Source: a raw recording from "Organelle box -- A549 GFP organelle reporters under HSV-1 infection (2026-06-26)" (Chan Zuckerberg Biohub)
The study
Live A549 human lung adenocarcinoma cells, each well carrying one GFP-tagged organelle marker, are filmed uninfected or with mCherry-tagged herpes simplex virus 1 (HSV-1) at MOI 3, on a spinning-disk confocal.

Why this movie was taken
It is one of 32 infected fields (wells B4, C4) with the ACTB marker; 9 uninfected fields (well A4) are the control. It was not chosen for what it shows and may be uneventful. Top left: GFP-tagged ACTB (actin cytoskeleton), a maximum projection that may not span the cells' whole depth. Top right: label-free phase reconstructed from brightfield, one plane. Bottom left: the virus's mCherry, which fills infected cells, one plane. Bottom right: Hoechst (DNA), one plane. Seven frames, at 0, 3, 6, 9, 12, 15 and 18 h after virus was added; 0.352 µm per pixel. Cells can move, divide or detach unseen between frames. Fluorescence is shown at fixed contrast with gamma 0.7, and the brightest parts can saturate. Bleaching, drift and focus are not corrected. Fields of one well may overlap and are not independent replicates.

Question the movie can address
Do the actin reporter, cell shape, viral mCherry signal and DNA stain change over 18 h after virus is added, and if so when and in which cells?

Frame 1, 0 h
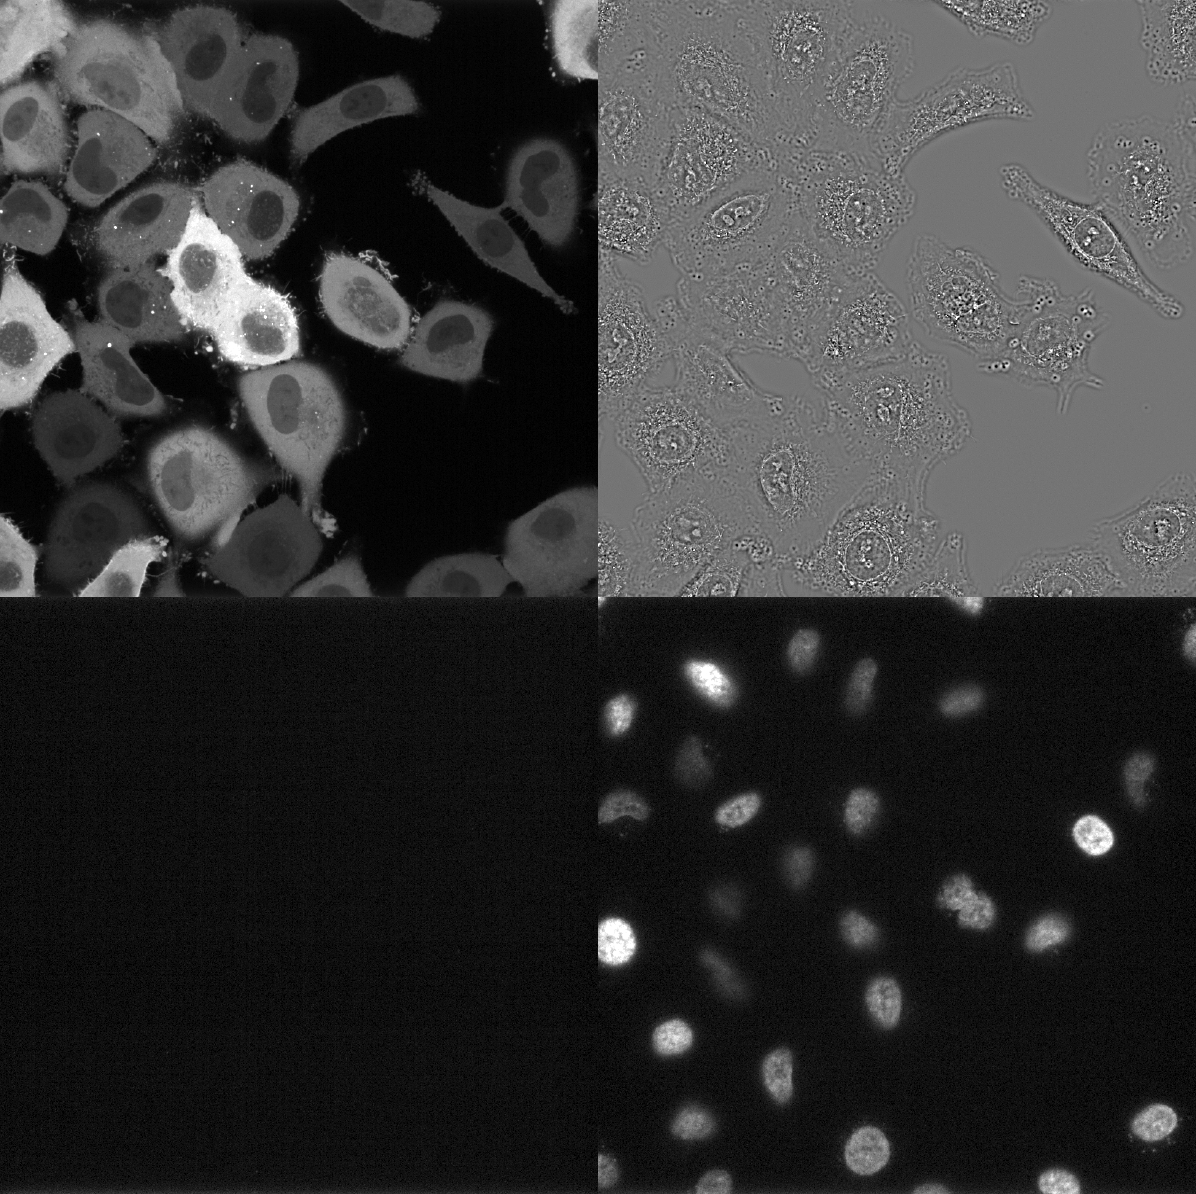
These A549 cells are lung epithelial cells whose shape and adhesion depend on actin exchanging between a soluble monomer pool and filaments in the cortex and protrusions. HSV-1 must fuse with the cell, cross the cortex and send its capsid along microtubules to the nucleus, where its genome is transcribed and replicated. In other work, infection goes on to reorganise actin, loosen adhesion and remodel host chromatin; the experiment asks whether and when that happens here, with mCherry reporting viral gene expression cell by cell.

At 0 h the cells look uninfected: mCherry is at background everywhere, as expected before viral genes have been expressed, so this cannot show which cells will become infected. They form a loose, well-spread sheet beside open substrate, with visible nucleoli and oval interphase nuclei, one bilobed. GFP-ACTB is mostly diffuse in the cytoplasm and lower in nuclei, with thread-like gaps where organelles, probably mitochondria, exclude it. That suggests a large soluble pool, although the projection could hide thin filaments. Filamentous actin is probably what supports the fine edge projections and the thin strands linking a spindle-shaped cell to its neighbour. Reporter level varies widely, probably reflecting expression and cell thickness, so each cell is best compared with itself.

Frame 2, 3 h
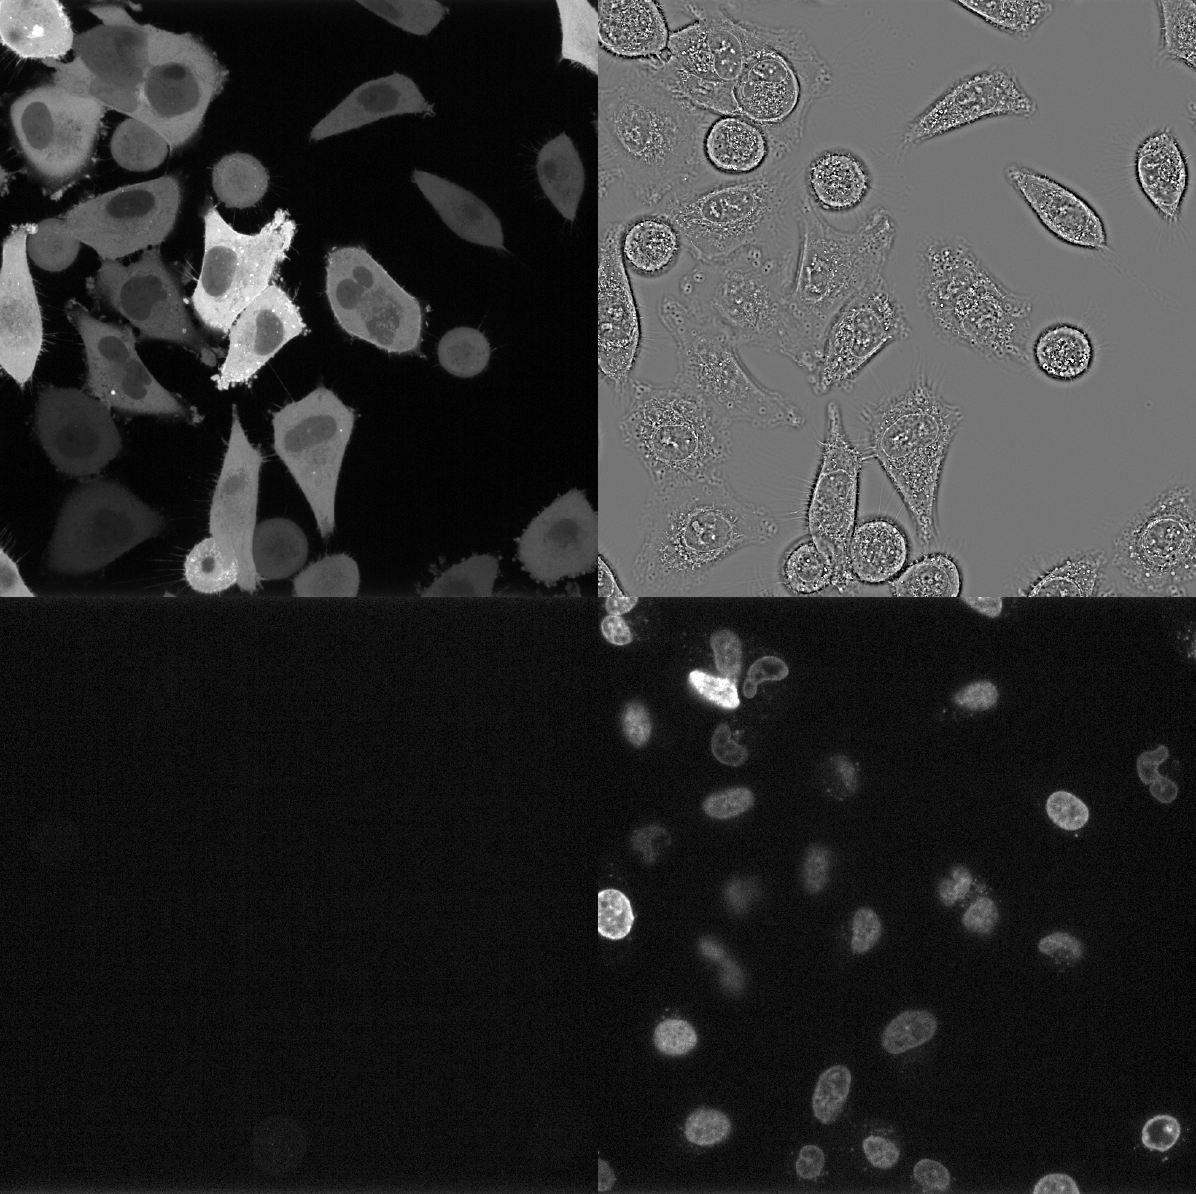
Many cells are giving up adhesion and spread area, and viral gene expression is just becoming detectable. Several cells have become compact spheres, others have narrowed, and fine filaments, probably retraction fibres, radiate from some edges; cells now cover about 41% of the field instead of 57%. The spindle cell has shortened and lost its links to its neighbour. This probably reflects weaker adhesion with continued cortical contraction, and in other work HSV-1-infected cells also round up (PMC5215335). Uninfected fields stay flat and gain cover over the same 3 h, so the contraction goes with virus exposure rather than with imaging. The rounded cells' nuclei are lobed or kidney-shaped without condensed chromosomes, which argues against mitosis.

mCherry is barely above background in two rounded cells. Other rounded cells lack visible signal, so shape change may precede detectable reporter, though this doesn't prove they are infected.

Hoechst now outlines some nuclear rims, most clearly in a still-spread cell whose nucleus was evenly stained before, suggesting chromatin is moving outward. That cell's mCherry is at most a trace above background, and two contracted cells with weaker rims have none. GFP-ACTB nuclear contrast fades in rounded cells, probably because the projection includes thicker cytoplasm, so it doesn't establish actin entry.

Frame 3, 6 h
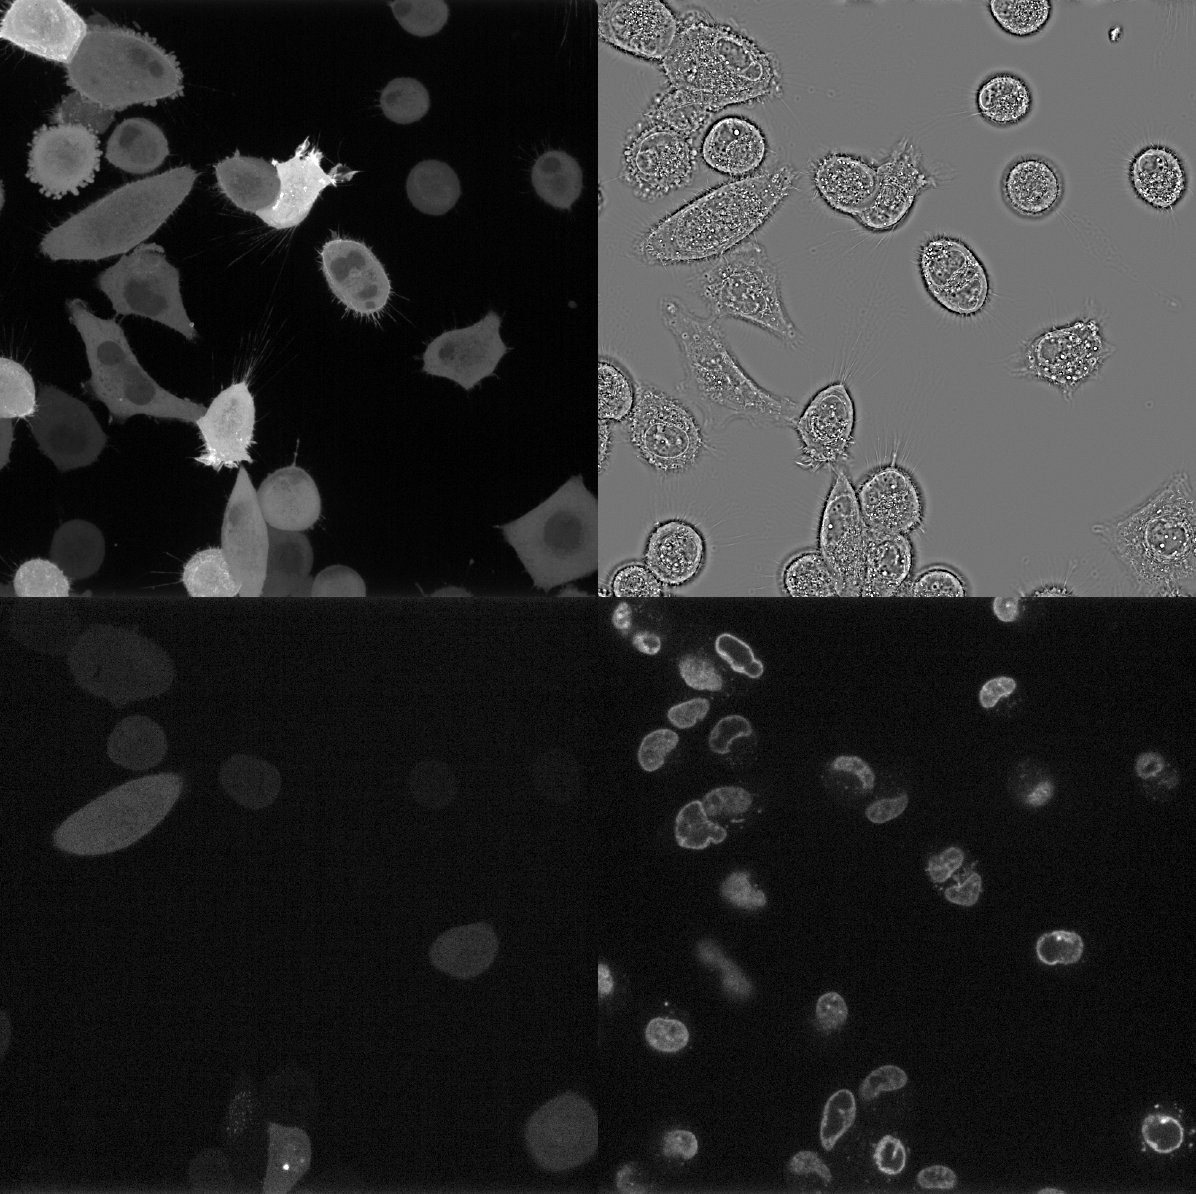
Viral gene expression is now clear in about a dozen cells, at uneven levels that suggest they are at different stages. In several mCherry-positive cells Hoechst has shifted from the nuclear interior to a rim. That fits viral replication compartments, probably expanding and pushing host chromatin outward, though this stain can't show them directly.

Cell shape doesn't track mCherry one-for-one. The multinucleate cell has contracted with no visible signal, while a positive cell near the field's edge remains spread. One sphere from 3 h appears to have spread again, now angular and mCherry-positive, so the early rounding was not always terminal. The brightest mCherry cell contains two nuclei within one outline where a spread and a round cell lay before, so fusion is possible, as is overlap.

The two strongest GFP-ACTB cells have separated and contracted, trailing long actin-containing retraction fibres, without clear mCherry. Another cell is covered in knob-like protrusions, probably blebs where membrane detaches from the cortex.

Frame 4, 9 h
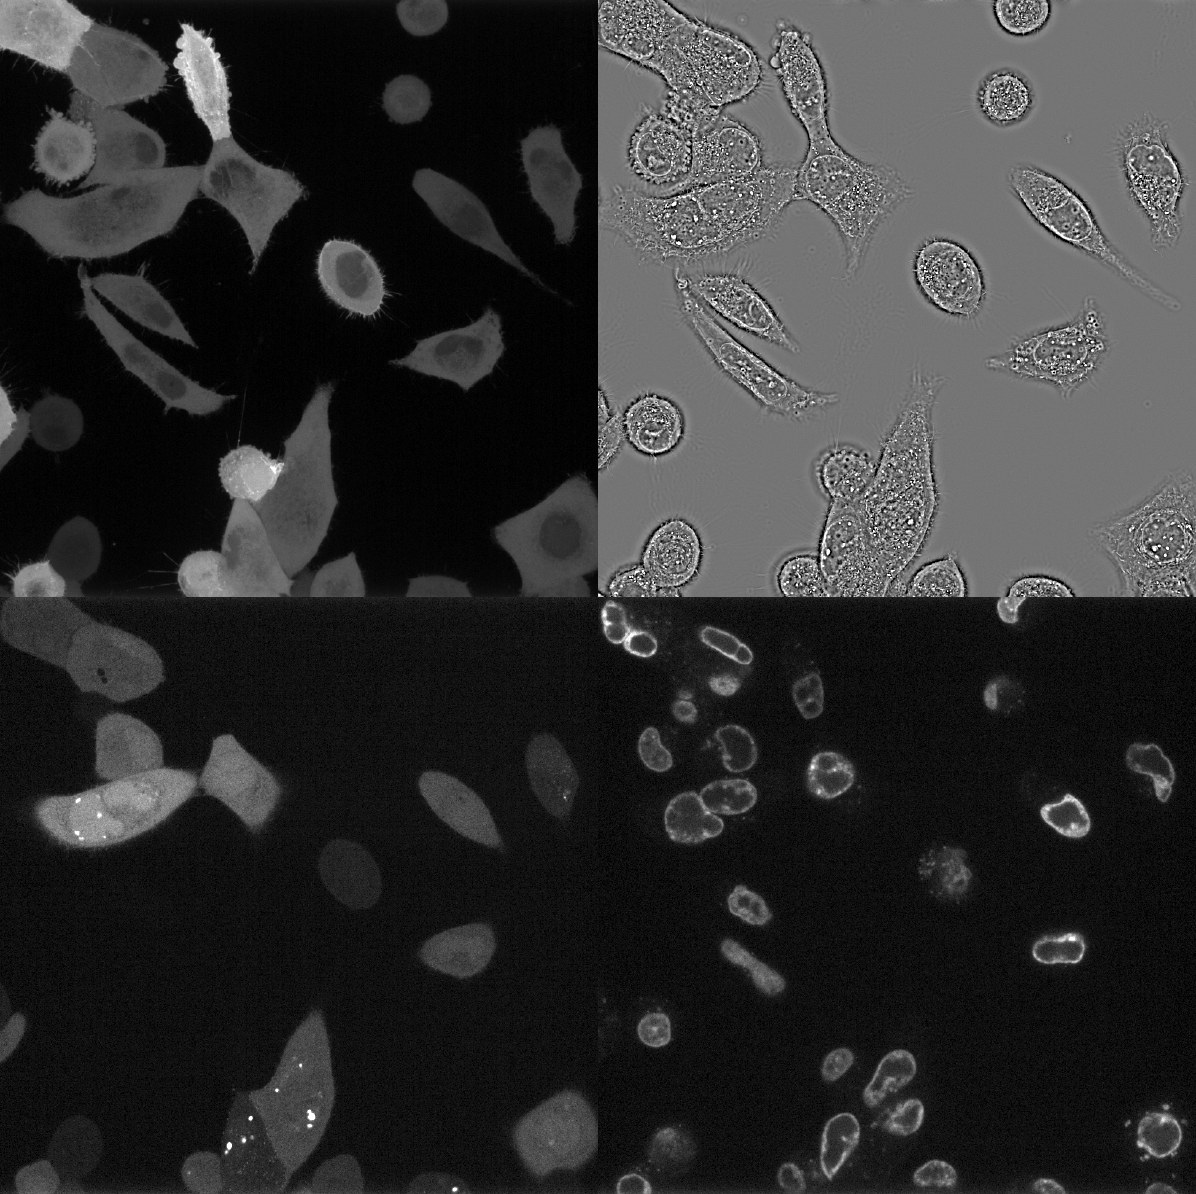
Viral gene expression has risen in most positive cells, and several of them are regaining adhesion rather than collapsing. Two round cells are now elongated, one drawing out a long tail, and the round partner of a strong GFP-ACTB cell has spread into a cornered shape. All three are clearly mCherry-positive, so their early rounding was reversible, probably through renewed actin-driven protrusion and attachment. Meanwhile three cells that were still flat at 6 h, with mCherry near background, have rounded or narrowed, and total cell cover is almost unchanged (30% to 32% of the field). Contraction and recovery are therefore running side by side, with cells out of step. Several cells still round have little or no mCherry.

The contracted multinucleate cell now shows weak mCherry, so there shape change preceded detectable reporter.

In the brightest cell, mCherry is higher over both nuclei. Bright puncta there and in the lower group all lie over nuclei, so they are probably nuclear assemblies of viral protein; tagged capsid protein can aggregate this way in other work (PMC3432071), but which protein carries mCherry here is not stated. Another spread positive cell holds two nuclei where a round cell and its positive neighbour lay; fusion is possible, as is overlap.

More than half the nuclei now show Hoechst rims and clumps around darker interiors, consistent with expanding replication compartments. GFP-ACTB remains mostly diffuse, without obvious new cables.

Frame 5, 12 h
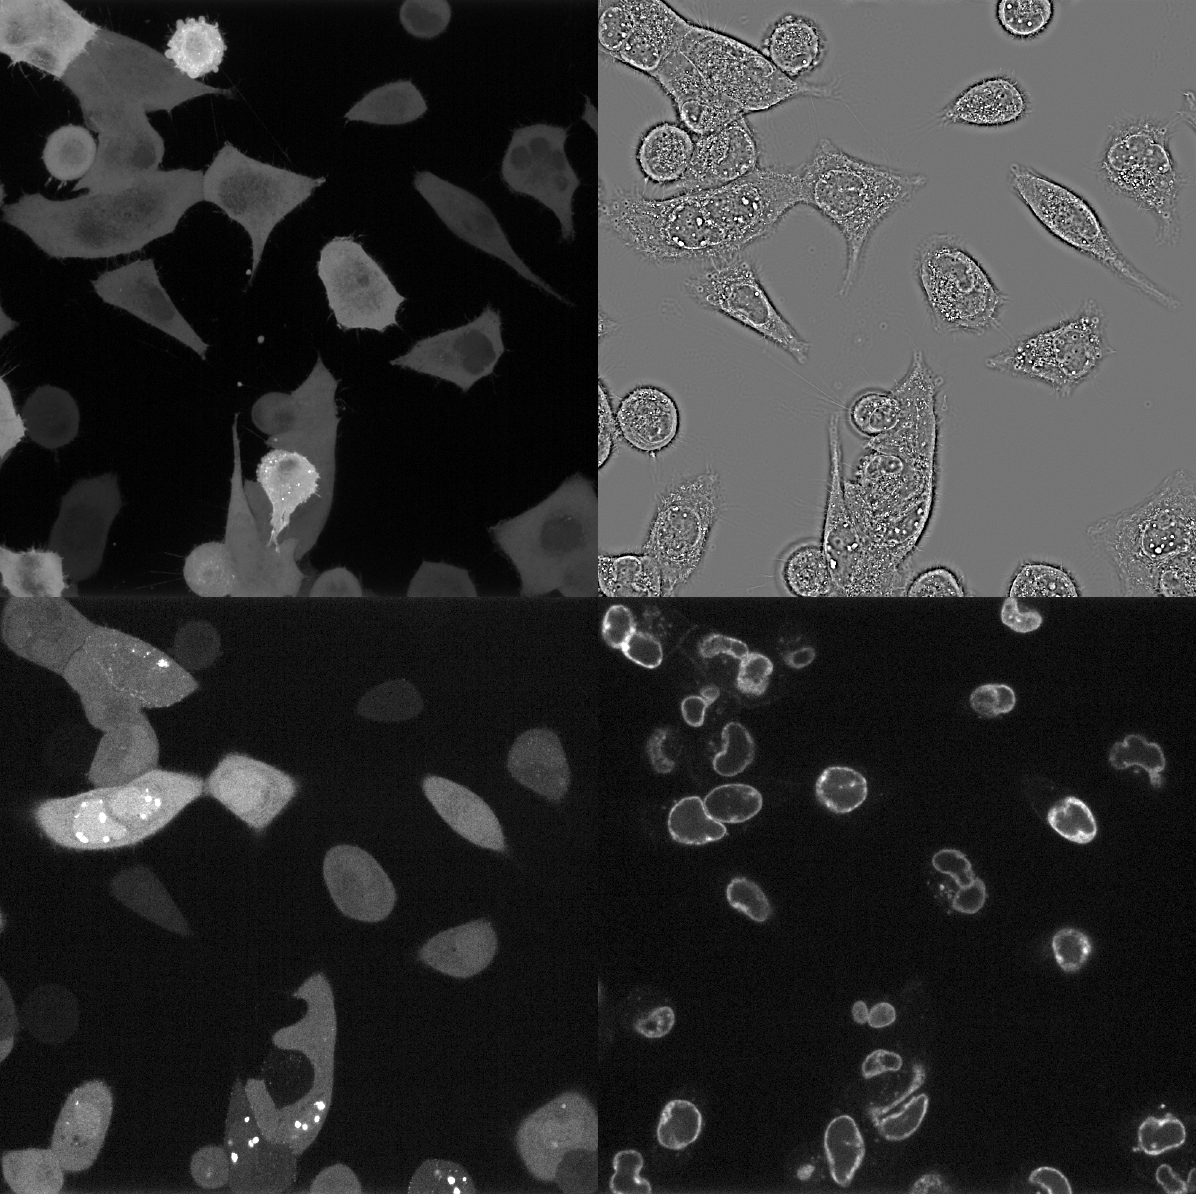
Some infected cells are still regaining adhesion while viral gene expression climbs. The dim round cell near the lower edge and the contracted multinucleate cell have spread, and both gained mCherry, so adhesion can recover during infection. HSV-1 proteins pUL7 and pUL51 stabilise focal adhesions in infected fibroblasts (PMC5215335), which is one possible reason. Recovery isn't universal: the strong GFP-ACTB cell that was elongated at 9 h is now a knobbly sphere with only faint mCherry, and total cell cover has barely changed.

Many of the bright mCherry puncta, now larger and more numerous, overlie Hoechst-rimmed nuclei, as in the binucleate cell. They are probably nuclear assemblies of viral protein, though the upper cluster also has a beaded arc outside its nuclei. Rimmed chromatin around dark interiors now characterises most nuclei.

The other strong GFP-ACTB cell, without clear mCherry, has moved onto or into a spread positive neighbour, excluding its mCherry and pressing against its now crescent-shaped nucleus. A second mCherry-negative round cell notches the same neighbour. Its two-lobed nucleus suggests it is the slender cell with the dumbbell-shaped nucleus, which has left its 9 h place and probably retracted along a thin fibre. Crawling over and partial engulfment both remain possible.

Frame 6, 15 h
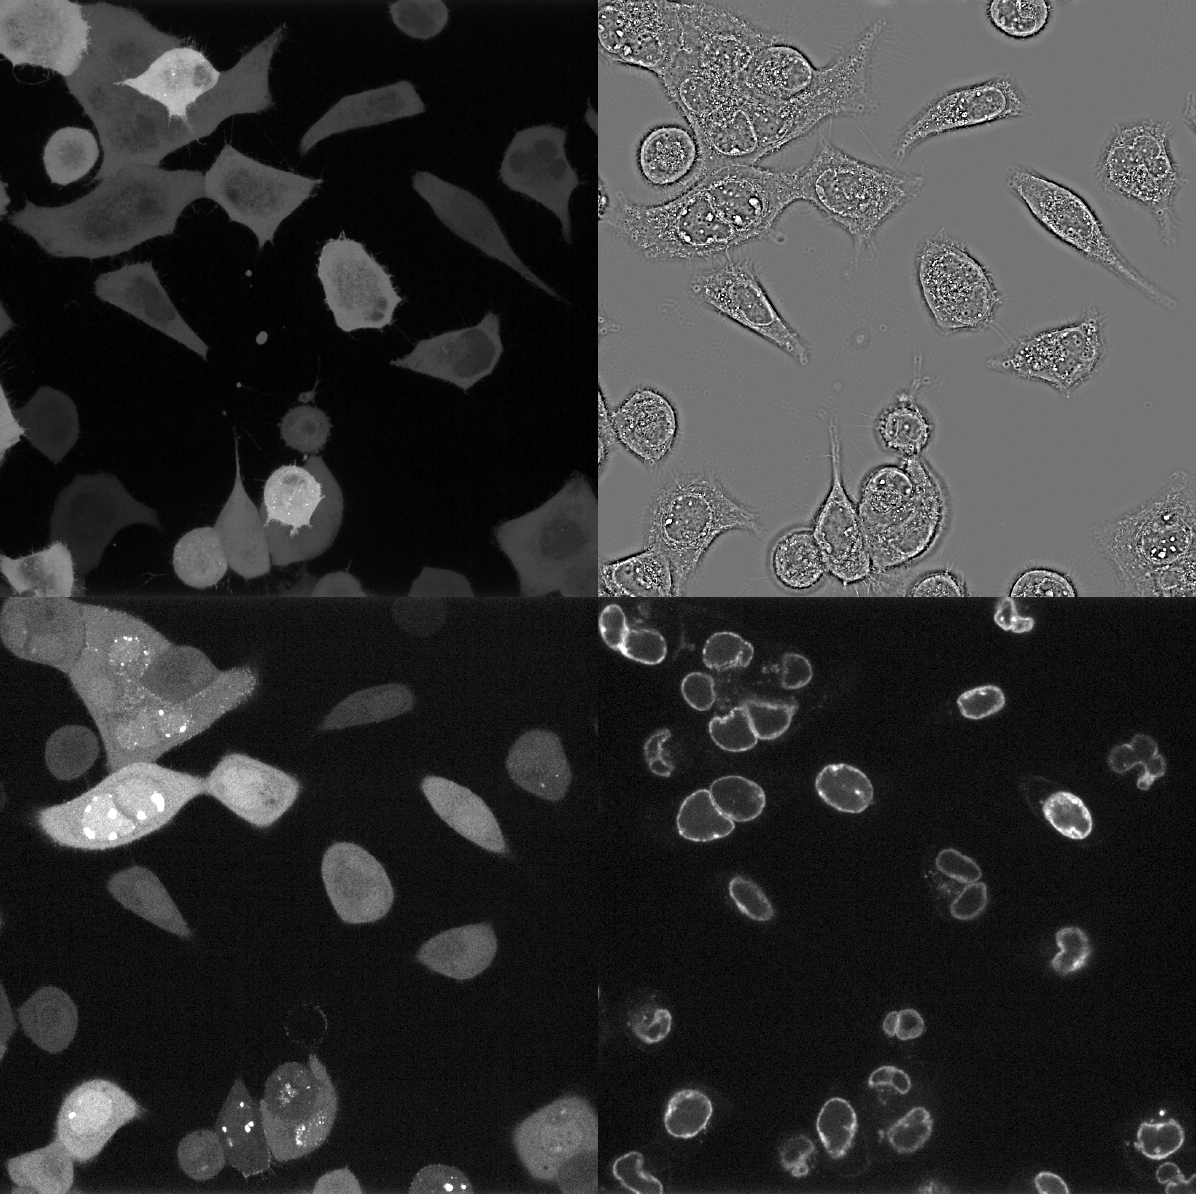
Infected cells are probably merging: in the upper cluster, borders visible earlier have faded, and one continuous mCherry sheet now holds several Hoechst-rimmed nuclei. GFP-ACTB, which differed between the two main cells there at 9 h, is now even across the sheet, as expected if their cytoplasm has mixed. HSV-1 glycoproteins can drive such fusion, though tight overlap isn't excluded. The knobbly strong GFP-ACTB cell has extended pointed processes onto this sheet and gained mCherry, so its rounding was reversible.

Viral expression is reaching late cells. A still-round cell beside the cluster is now positive, while another at the field's edge, barely above background at 12 h, gained signal and a cornered shape. The cell that respread near the lower edge has about doubled its mCherry. Several rimmed nuclei have become larger and smoother, as happens when replication compartments expand (PMC6832731), and the binucleate cell's nuclear puncta have enlarged.

In the lower group, the spread neighbour has contracted. The strong GFP-ACTB cell against it now shows mCherry and puncta, though overlap could contribute. The round cell with the two-lobed nucleus has separated, so it wasn't engulfed. It is dark inside but outlined by mCherry dots, probably surface-bound particles or virus. GFP-ACTB remains mostly diffuse.

